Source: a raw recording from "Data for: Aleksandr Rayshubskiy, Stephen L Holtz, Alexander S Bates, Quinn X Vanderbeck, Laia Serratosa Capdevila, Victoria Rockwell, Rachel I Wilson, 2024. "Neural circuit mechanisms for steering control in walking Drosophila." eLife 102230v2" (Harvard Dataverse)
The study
The paper concerns how neural circuits control steering in walking Drosophila. This part of the deposit holds 177 two-photon trials of the central complex, from four experimental and four control flies. It appears to have been collected to test how puffs meant to activate P-EN1 neurons affect E-PG compass neurons; this purpose is inferred from file names.

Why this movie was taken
It is one trial (15) of experimental fly 17, not chosen for what it shows. Inferred genotype: GCaMP6f (brighter when calcium rises) in E-PG neurons, and the ATP-gated channel P2X2 in P-EN1 neurons; controls lack the P-EN1 driver. Top: green, inferred GCaMP6f; magenta, red detector, source unknown. Bottom: green dF/F of the same field, black-red-yellow-white for 0 to 3.8, baseline each pixel's 20th percentile. There are 250 frames, 0.2421 s each, covering 0 to 60.5 s. Inferred puffs: 8.9, 25.6, 41.9, 51.0 and 60.1 s; substance (presumably ATP), dose and site unrecorded. Each frame averages 3 volumes of 16 planes, so depths overlap. Smoothed, not motion corrected: brain movement can change dF/F. Neuropil not named; orientation and scale unknown; walking not shown.

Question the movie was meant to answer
Does the level or position of the green signal change over the trial, and does any change relate to the puff times?

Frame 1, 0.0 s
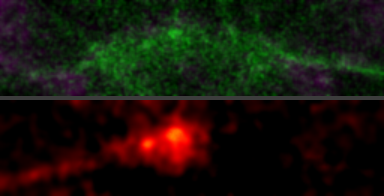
E-PG neurons are the fly's compass cells. In other work, each E-PG neuron receives input in one wedge of the ellipsoid body and sends output to the protocerebral bridge and gall. Recurrent excitation and broad inhibition hold a single bump of activity whose position tracks heading. P-EN neurons, which receive E-PG input in the bridge and project back to the ellipsoid body with an offset, push that bump around as the fly turns (PMC5440168). Here, ATP puffs would presumably open P2X2 and depolarise P-EN1 cells, testing whether they move or reshape E-PG activity.

The compass already holds a localised bump, almost 9 s before the first inferred puff, so this activity is not driven by a puff in this trial. E-PG GCaMP6f fills an arched neuropil around a darker centre, possibly the ellipsoid body, but calcium is well above baseline only near its apex, in two adjoining foci, while the neighbouring half stays near baseline. A fainter rise along a process leaving the active flank is uncertain: red tissue also looks dimmer than usual in this opening frame, so an unsettled scan or brain position could mimic activity in so thin a structure. The opposite process is bright in raw GCaMP6f yet flat in dF/F, so its brightness reflects steady signal rather than a current calcium rise.

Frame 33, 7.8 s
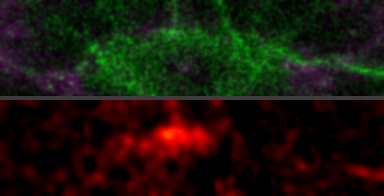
The E-PG bump moves by itself before any puff: calcium leaves the apex, goes down one flank and comes back. It is still near the apex at 1.2 s, sits lower and weaker in the flank by 2.7 s, and is barely above baseline at 3.9 s. It is a diffuse flank patch at 5.1 s, then refocuses at the apex by 6.6 s and spreads slightly past it by 7.8 s. Raw GCaMP6f dims and recovers at the apex in step, while the red landmarks stay roughly in place, so brain movement alone is an unlikely cause.

In other work, turning makes P-EN neurons shift the bump, which probably explains this drift, but walking is not shown. The weak phase may mean lower activity, a bump partly outside the field, or a high flank baseline compressing dF/F.

The flank process active at 0.0 s stays quiet when the apex reactivates, weakening my earlier suggestion that it shares the bump's activity. Any puff effect must exceed this spontaneous movement.

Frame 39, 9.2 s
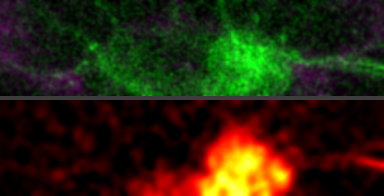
The E-PG compass abruptly relocates its activity to the opposite flank as the first inferred puff arrives at 8.9 s. Until 8.7 s a modest bump wanders between the apex and the flank beside it, while the far flank stays near baseline. At 9.0 s calcium rises broadly across that far flank while a weak apical focus persists. By 9.2 s the new bump reaches a dF/F of roughly 2.5 to 3, far above the earlier bump, and the apical focus is gone.

Two foci briefly coexist with no visible sweep between them, so this looks like a jump, unlike the earlier drift. Raw GCaMP6f brightens too and the red landmarks barely move, arguing against brain movement.

Probably ATP depolarised P-EN1 cells, which excited E-PG neurons there, and broad inhibition then silenced the old bump. A startle-driven turn, mechanical effects or off-target ATP remain possible; repeated puffs and controls must separate these.

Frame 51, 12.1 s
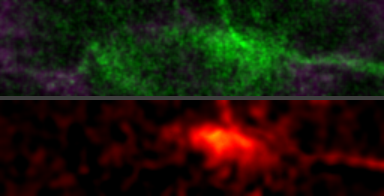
The E-PG bump does not stay where the first puff appeared to send it. It strengthens, moves down the flank, then returns and climbs toward the apex, weakening as it goes. At 9.7 s its dF/F is at the top of the scale, low on the flank. By 10.2 to 10.7 s activity lies along the lower edge of the field, so the bump may be partly out of view and its fading overstated. At 11.2 s the flank is strongly active again, and by 12.1 s a smaller focus sits on the apical shoulder.

Probably a brief P-EN1 drive pushed the bump, and recurrent E-PG activity carried it on once the drive faded; a turn by the fly could do the same.

From 9.7 to 10.7 s small bright spots stand out beside the flank and the lateral process forks. The red landmarks neither move nor dim, and the spots rise and fade with calcium low on the flank, so they are probably neurites of the E-PG cells active there. A depth shift large enough to create the response is therefore unlikely, and the bump's return to the shoulder at 12.1 s, with the spots faded, fits real movement of activity.

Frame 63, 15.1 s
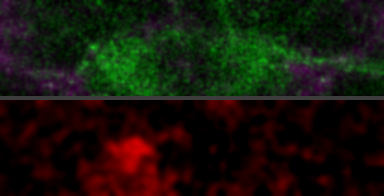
The E-PG compass keeps moving long after the puff, and then changes flank with no puff at that time. The bump spreads back to the apex by 12.6 s, reverses down the same flank, and strengthens there at 13.6 s. It sinks lower and weakens by 14.6 s. At 15.1 s that flank is near baseline and a weaker, diffuse bump occupies the opposite one. Raw GCaMP6f shifts the same way while the red landmarks hold, so activity probably moved, not tissue.

The bump was descending beforehand and the new patch reaches the lower edge of the field, so it may have travelled quickly through an unseen part of a ring; a jump is equally possible. A turn could drive either. This means abrupt relocation alone does not identify a puff effect, weakening my reading of 9.0 s.

I also called the bright lateral process steady, but its calcium rises modestly while its adjoining flank is active and falls by 15.1 s, so it probably carries E-PG neurites sharing that activity.

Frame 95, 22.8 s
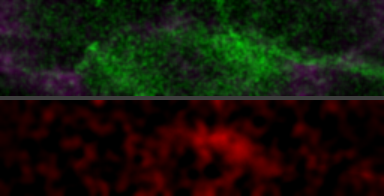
Without any puff, the E-PG compass keeps switching flanks, and here its route can be followed: it sweeps across the apex. Calcium on the flank away from the puff response weakens into both flanks and the apex by 16.3 s, reappears low on that first flank near 17 s, and is faint at 17.7 s. A bump stands on that side's shoulder at 18.2 s, spans the apex by 18.7 s and sits on the puff-recruited flank at 19.0 s. It then recrosses the apex at 19.4 to 19.7 s and fills the opposite flank by 20.2 s. Activity is weak across the apex at 21.6 s, flickers on the opposite flank at 22.4 s, and gathers on the puff-recruited apical shoulder by 22.8 s. Raw GCaMP6f follows the strong switches.

Each crossing takes about a second and activates neighbouring regions in order, as expected of a bump carried round a ring; turning probably drives it. The diffuse phases could be a fast bump blurred by averaging and slow indicator decay, or a bump that has lost focus.

The puff-recruited flank therefore also activates spontaneously, but on its upper part, with the low flank near baseline. Peaks here, roughly 1.3 to 1.6 dF/F, are well below that just after 8.9 s, leaving amplitude, low-flank onset and repeatable timing as better tests.

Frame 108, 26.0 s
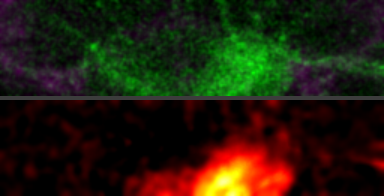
The second inferred puff, at 25.6 s, is followed by another strong E-PG response, on the same flank as the first. Beforehand the bump crosses the apex toward the opposite side by 23.8 s, fades, and leaves only weak calcium in both flanks at 25.0 s and near-baseline activity at 25.5 s. By 26.0 s dF/F on the puff-recruited flank reaches roughly 3, with weaker activity along the lower edge, while the apex and opposite flank are quiet. Raw GCaMP6f brightens and the adjacent red landmark stays put, so tissue movement is unlikely to explain most of this.

The response passes the amplitude and timing tests I proposed, strengthening a puff-linked effect. Probably P-EN1 cells excite a fixed set of E-PG neurons, and broad inhibition suppresses the rest. With little activity to displace this time, the puff appears to create a strong bump, not just shift one. Two responses still cannot exclude startle or off-target ATP, and the lower edge cuts off the bump.

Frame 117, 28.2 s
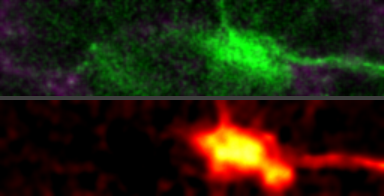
The E-PG response peaks within about a second of the 25.6 s puff, then travels as a bump instead of fading in place. Calcium saturates the scale low on the flank at 26.2 to 26.7 s, reaching along the lower edge. By 27.2 s the lower edge has largely cleared and a compact bump fills the flank. It then shifts toward the apical shoulder by 28.2 s, still at roughly 3 dF/F, while the opposite flank stays near baseline.

After the first puff, activity also went from the lower edge to the flank to the shoulder on a similar timescale, so the path as well as the onset seems repeatable. GCaMP6f usually decays too fast to explain a shifting peak, so E-PG cells probably keep firing through recurrent excitation, lingering P-EN1 drive or a turn.

The lateral process becomes clearly active, strengthening the view that it carries E-PG neurites, and a thin ascending process joins by 28.2 s. Steady red landmarks argue against lateral motion, but a depth shift could sharpen these processes.

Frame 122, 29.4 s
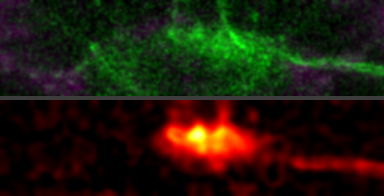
The E-PG bump keeps climbing, from the puff-recruited flank across the shoulder to the apex. Calcium at the flank's outer end drops by 28.7 s, while the leading edge gains activity and holds the strongest focus by 29.2 to 29.4 s. Active regions overlap throughout, so this is a sweep through neighbouring E-PG cells, unlike the abrupt puff onsets. The bump reaches the apex about 3.8 s after the puff, close to the 3.7 s after the first, adding to the case for a repeatable path, though similar turns could produce it.

Raw GCaMP6f dims while peak dF/F stays near 3, probably because the apex has a lower baseline, so total activity may be falling.

A second ascending process becomes faintly active above the new focus, as expected if successive E-PG groups send neurites out at different points. The lateral process stays active after its adjoining flank quietens, so it probably carries neurites from more than that flank, or its calcium clears slowly.

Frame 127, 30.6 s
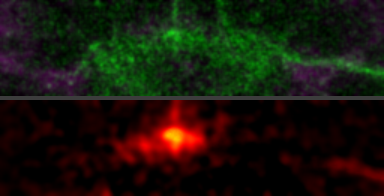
The E-PG bump narrows and stalls at the apex, then weakens. Calcium leaves the trailing shoulder by 30.1 s, while the focus beneath one ascending process peaks at over 3 dF/F, then stays in place and falls to roughly 2 by 30.6 s. Weak activity reaches from it into the upper part of the opposite flank, and raw GCaMP6f becomes more even across the arch. Probably the puff-related drive has faded and the bump is returning to the modest levels seen before puffs.

Activity in the ascending processes hands over in the same order as in the neuropil: the one above the shoulder fades as the apical one strengthens, supporting separate neurites from successive E-PG groups. The lateral process dims more slowly, consistent with slow calcium clearance.

After the first puff the bump turned back down the recruited flank from the apex. Here it leans weakly the other way, so any repeatable path may end at the apex, with turning or spontaneous drift probably deciding what follows.

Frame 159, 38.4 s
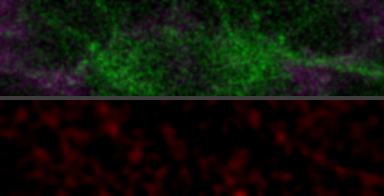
The E-PG bump swings back and forth across the apex, weakening between swings, then fades to near baseline before the third puff. Calcium moves onto the shoulder of the puff-recruited flank at 31.3 s, at roughly 2.4 dF/F, and is weaker there by 31.8 s. A weak patch appears on the opposite shoulder at 32.6 s. The bump returns across the apex to the recruited shoulder by 33.3 s, shows weakly on the opposite flank at 33.8 s, and spans the apex and opposite shoulder at 34.5 s, with raw GCaMP6f following. Peaks from 33 s are about 2, so E-PG activity is back near pre-puff levels. The reversal means I ended the repeatable path at the apex too soon: as after the first puff, the bump turned back, though later.

At 35.7 s calcium is close to baseline, but a spontaneous bump of about 1.3 then forms on the recruited flank at 36.2 to 36.9 s. It fades as a weaker patch appears on the opposite flank by 37.7 s, and little remains at 38.4 s. Both flanks keep similar raw GCaMP6f while the apex dims, so the bump may have weakened, spread out or entered an unseen part of a ring. Similar lulls at 17.7 and 25.5 s, and activity re-forming after the one at 35.7 s, suggest a recurring state, perhaps linked to behaviour, rather than lasting puff-induced suppression.

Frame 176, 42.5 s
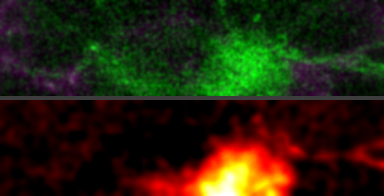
The third inferred puff, at 41.9 s, is again followed by strong E-PG activity on the same flank, making three responses to three puffs. First, a spontaneous bump forms on the upper part of that flank and its shoulder by 39.1 s at roughly 1.3 dF/F, then fades by 41.1 s. At 41.8 s only weak calcium spans the apex and opposite flank. By 42.5 s the recruited flank reaches the top of the scale, with its peak at the lower edge and weaker activity along that edge toward the other flank.

A similar response from differing starting states favours P-EN1 cells exciting a fixed E-PG group over a push that depends on bump position. The spontaneous bump shows that use of this flank alone does not mark the puff effect; amplitude, timing and onset low on the flank do.

As after the earlier puffs, a small spot beside the flank brightens and the lateral process looks forked. Both follow calcium low on the flank while the red landmarks neither shift nor dim, so they probably mark neurites of the recruited E-PG cells, with the second branch belonging to the lowest group. Brain movement is a poor explanation for the response.

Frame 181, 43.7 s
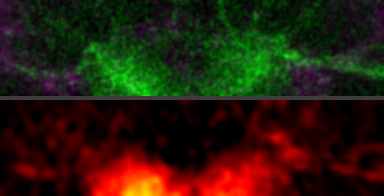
The E-PG response peaks on the puff-recruited flank about a second after the 41.9 s puff, as it did after the second puff, but activity then crosses to the opposite flank. dF/F saturates low on the recruited flank at 42.8 to 43.0 s and weakens through 43.5 s, while activity spreads along the lower edge. By 43.7 s the opposite flank holds the stronger peak, at roughly 2.5, and the recruited flank has dropped to about 1.3. Raw GCaMP6f follows, and the apex stays near baseline.

The onset flank is consistent across puffs, but this crossing departs from the first two responses, so the later route is less fixed. Probably P-EN1 drive sets where the bump starts, then turning or recurrent dynamics decide its direction. The continuous lower-edge activity supports a route between flanks that avoids the apex, as I suggested at 15.1 s.

The final drop, about half in one frame, suggests E-PG firing there stopped abruptly, perhaps through inhibition from the new bump. The red landmarks hold, and one flank rises as the other falls, which favours a real move of activity over brain movement.

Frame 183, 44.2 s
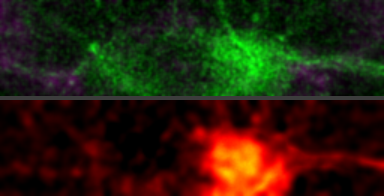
The E-PG bump returns from the opposite flank to the puff-recruited flank within half a second. At 44.0 s the opposite flank has already weakened to a low band along the lower edge, still joined to a growing peak low on the recruited flank. By 44.2 s activity has climbed to fill the recruited flank at roughly 2.4 dF/F, while the opposite flank is near baseline. Raw GCaMP6f follows.

The crossing was therefore a brief excursion, and the early route still resembles the others: lower-edge activity again precedes a compact bump on the recruited flank, about 2.3 s after the puff, as after the first. Probably lingering P-EN1 drive, or a turn, pulls the bump back, and broad inhibition silences its rival.

The spots beside the recruited flank fade and the lateral process looks unbranched again as activity leaves the low flank and lower edge. That fits neurites of the lowest E-PG group falling quiet while the lower branch stays active with the flank above.

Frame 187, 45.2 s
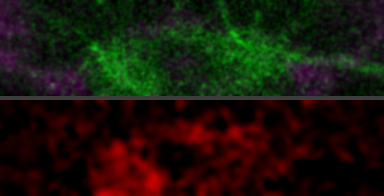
The puff-recruited E-PG activity starts up its usual path, then collapses before forming a strong apical bump, and the compass shifts weakly to the opposite flank. At 44.5 s the bump clears the lower edge and concentrates higher on the recruited flank, still at roughly 2 dF/F. It then fades largely where it is, to about half by 44.9 s, and only scattered weak calcium spans the shoulder and apex by 45.2 s. The lateral process dims too. Meanwhile calcium builds low on the opposite flank from 44.7 s, reaching only about 1; raw GCaMP6f follows and red landmarks hold.

Such a rapid fade suggests those E-PG cells largely stopped firing and their calcium cleared. Probably the P-EN1 drive ended and recurrent excitation could not sustain the bump against inhibition; a turn could also have redirected it.

The repeatable path needs limiting: lower edge to flank recurs, but a strong later sweep to the apex does not.

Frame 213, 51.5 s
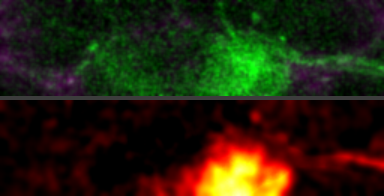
The fourth inferred puff, at 51.0 s, is again followed by strong E-PG activity on the same flank, making four responses to four puffs. Beforehand, the weak bump climbs from the opposite flank to the apex by 47.4 s, then gives way to faint calcium on the recruited flank. Only low activity there and along the lower edge remains at 50.5 s. By 51.5 s dF/F on the recruited flank exceeds 3, highest at the lower edge, while the apex and opposite flank are quiet. Raw GCaMP6f brightens too.

This puff came about 9 s after the last, rather than 16 to 17 s, yet the response rises as fast and as high at this stage. The pathway, probably P2X2 in P-EN1 cells driving E-PG neurons, therefore recovers largely within that time. Faint activity was already there, so this is stronger evidence for amplification than relocation.

Spots beside the flank brighten again and the lateral process lights mainly in its outer part. With the red landmarks unchanged, these probably report the recruited E-PG cells' neurites rather than a puff-linked depth shift. Startle remains possible on this trial alone.

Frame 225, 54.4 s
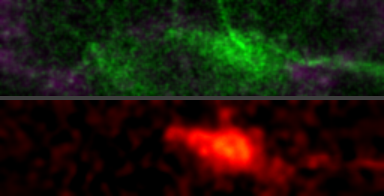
The E-PG response peaks about a second after the 51.0 s puff, as after the second and third, then nearly collapses before a bump re-forms higher up. At 52.0 s calcium saturates the scale low on the recruited flank and spreads along the lower edge. It shrinks against that edge by 52.5 to 52.7 s and falls to roughly 1 by 53.5 s. Weak activity moves up the flank by 53.9 s, then strengthens to about 2 on the shoulder, with an arm toward the apex and the ascending process above it faintly active. Raw GCaMP6f follows; its peak rise over the flank is about a third smaller than after the earlier puffs, so recovery after the 9 s gap may be incomplete, or less ATP arrived.

Decaying calcium cannot explain this regrowth, so E-PG cells there probably fired anew, through recurrent excitation, residual P-EN1 drive or a turn. A spontaneous bump of this size is also possible.

Activity reaches the shoulder about 3.4 s after the puff, near the earlier timings, so my 45.2 s note dismissed the later climb too firmly. The spots beside the flank fade with the low-flank activity while the red landmarks hold, so the fall is probably real rather than a change in depth.

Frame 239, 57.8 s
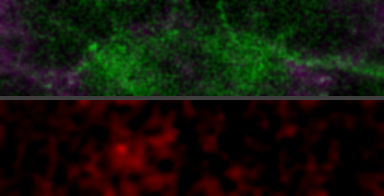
The E-PG bump briefly strengthens as it extends from the puff-recruited shoulder toward the apex, then loses its strength in steps. Calcium peaks near 3 dF/F at 54.9 s, about 3.9 s after the puff, close to the times at which the first two responses reached the apex. This exceeds the spontaneous bumps seen so far, so my 54.4 s suggestion of a spontaneous bump now looks less likely, and lingering P-EN1 drive or recurrent excitation more likely. The ascending and lateral processes brighten too, as expected of neurites from the active E-PG cells.

Activity holds at about 2 on the shoulder at 55.6 s, drops sharply by 56.1 s, partly recovers across apex and shoulder, and is gone there by 57.8 s. A weak patch of about 1 then sits on the opposite flank, where raw GCaMP6f also rises. Probably drive faded and the compass returned to its own weak, wandering state; a turn could contribute.

The spots beside the recruited flank stay dim throughout, as expected if they follow the low-flank cells, which are now near baseline.

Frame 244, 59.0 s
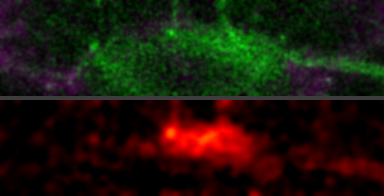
The E-PG compass switches flanks again and rebuilds a bump without a puff, 8 s after the fourth and about a second before the fifth. The weak patch on the opposite flank lasts to 58.1 s. At 58.3 s faint calcium is present on both sides, with no clear sweep across the apex, and by 58.6 s activity gathers on the puff-recruited shoulder. It then grows toward the apex, reaching roughly 2 dF/F at 59.0 s, and raw GCaMP6f brightens over the same arc.

A turn, or recurrent excitation winning over inhibition on the other flank, could produce this. Both ascending processes and the lateral process become active at about the same time, by 59.0 s, when the bump spans shoulder and apex. That again suits neurites of the active E-PG groups, but their order cannot be resolved here.

This rise takes under a second, so rapid onset alone is not puff-specific. A spontaneous bump near 2 also means my 54.4 s regrowth needs no puff drive, although its later peak near 3 remains unusual. Puff onsets still differ by being stronger and lower on the flank.

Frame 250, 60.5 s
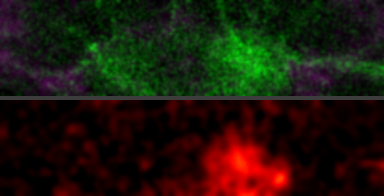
The fifth inferred puff, at 60.1 s, is followed by E-PG activity on the same flank as before, making five responses to five puffs. Beforehand, the unprompted apical bump peaks at about 2.2 dF/F at 59.3 s, then fades and leans toward the opposite flank. At 60.3 s only weak apical calcium remains and the recruited flank is near baseline. By 60.5 s that flank, down to the lower edge, reaches roughly 2, while the apex is quiet and no sweep links them. Raw GCaMP6f brightens there as red landmarks hold.

As at 9.0 s, this looks like a jump against the bump's drift, probably P-EN1 drive exciting a fixed E-PG group while inhibition clears the remnant. Recording stops one frame into the response, so its size cannot be compared.

The 59.3 s bump shows that peak amplitude anywhere in the neuropil is a weak test. The low flank is a better one: away from puffs its mean dF/F never passes about 0.4, against 1 in this first frame and above 3 at the earlier peaks. Repeated timing and low-flank onset therefore mark the puff effect, although this trial alone cannot exclude startle or off-target ATP.

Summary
E-PG neurons are the fly's compass cells. In other work, recurrent excitation and broad inhibition hold one bump of activity, which P-EN neurons shift as the fly turns, and activating P-EN cells raises E-PG calcium (PMC5440168). Here the bump sits at the apex of the arch at 0.0 s and wanders unprompted. It switches flanks around 15 s, crosses the apex and back between 18 and 20 s, and swings across it repeatedly from 31 to 35 s. It nearly disappears several times, for example at about 17.7, 25.5, 35.7 and 38.4 s.

All five inferred puffs (8.9, 25.6, 41.9, 51.0 and 60.1 s) are followed within about half a second by a strong calcium rise on the same flank. The first four, followed throughout, peak 0.8 to 1.1 s after the puff, low on that flank, and spread along the lower edge. Activity then usually moves up the flank, reaching the apex about 3.7 s after the first two puffs and near 3.9 s after the fourth. After the third, it briefly visits the opposite flank and fades by 45.2 s. Probably P-EN1 cells excite a fixed E-PG group, inhibition suppresses the rest, and recurrent excitation, lingering drive or turning moves the bump onward.

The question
Yes: both level and position of E-PG GCaMP6f change, with and without puffs, and part of the change is tied to the puffs. The same flank brightens at 9.0–9.2, 26.0, 42.5, 51.5 and 60.5 s, from differing starting states. The first and fifth look like relocations; the second to fourth mostly build a strong bump from weak activity.

Use of that flank, speed and peak amplitude alone are not diagnostic, because spontaneous bumps use its upper part (19.0 s), form in under a second (58.6–59.0 s) and reach about 2.2 dF/F (59.3 s). Strong activity low on the flank is: its mean dF/F exceeds 3 after each of the first four puffs but stays below about 0.5 away from puffs.

Other trials of the deposit support a P-EN1 cause. Trials from experimental flies 19 and 23 also rise at a fixed low part of the neuropil after every scored puff, by about 2.3 and 1.4 dF/F on average; in fly 23 activity elsewhere falls. Control trials without the driver (flies 01 and 04) show no puff-locked rise above chance. This makes startle, mechanical effects or ATP acting without P-EN1 P2X2 unlikely as the main cause, though one trial per fly is a small sample and puff site, dose and walking are unknown. Brain movement is also a poor explanation, because red landmarks neither shift nor dim after puffs.

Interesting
1. E-PG activity often climbs the recruited flank after a puff, and at 53.5–54.4 s it nearly collapses and then regrows higher up. This could mean network dynamics outlast P-EN1 drive. The movement is fairly certain, its cause is not. Compare walking traces, immobilised flies and P-EN1 silencing just after the puff.

2. The compass repeatedly drops to near baseline (17.7, 25.5, 35.7, 38.4 s). E-PG cells may lose a focused bump in some behavioural states, or the bump may enter an unseen part of a ring. Confidence is low for either. Image the whole neuropil alongside walking speed, without averaging volumes.

3. Thin processes report which part of the neuropil is active. The ascending process above the shoulder peaks at 28.4 s and the apical one at 29.9 s, each with the neuropil beneath it, while small spots and one lateral branch follow the low flank after puffs. They are probably neurites of different E-PG groups, with moderate confidence. Single-cell labelling could trace them, and motion-corrected imaging could test how well they report bump position.

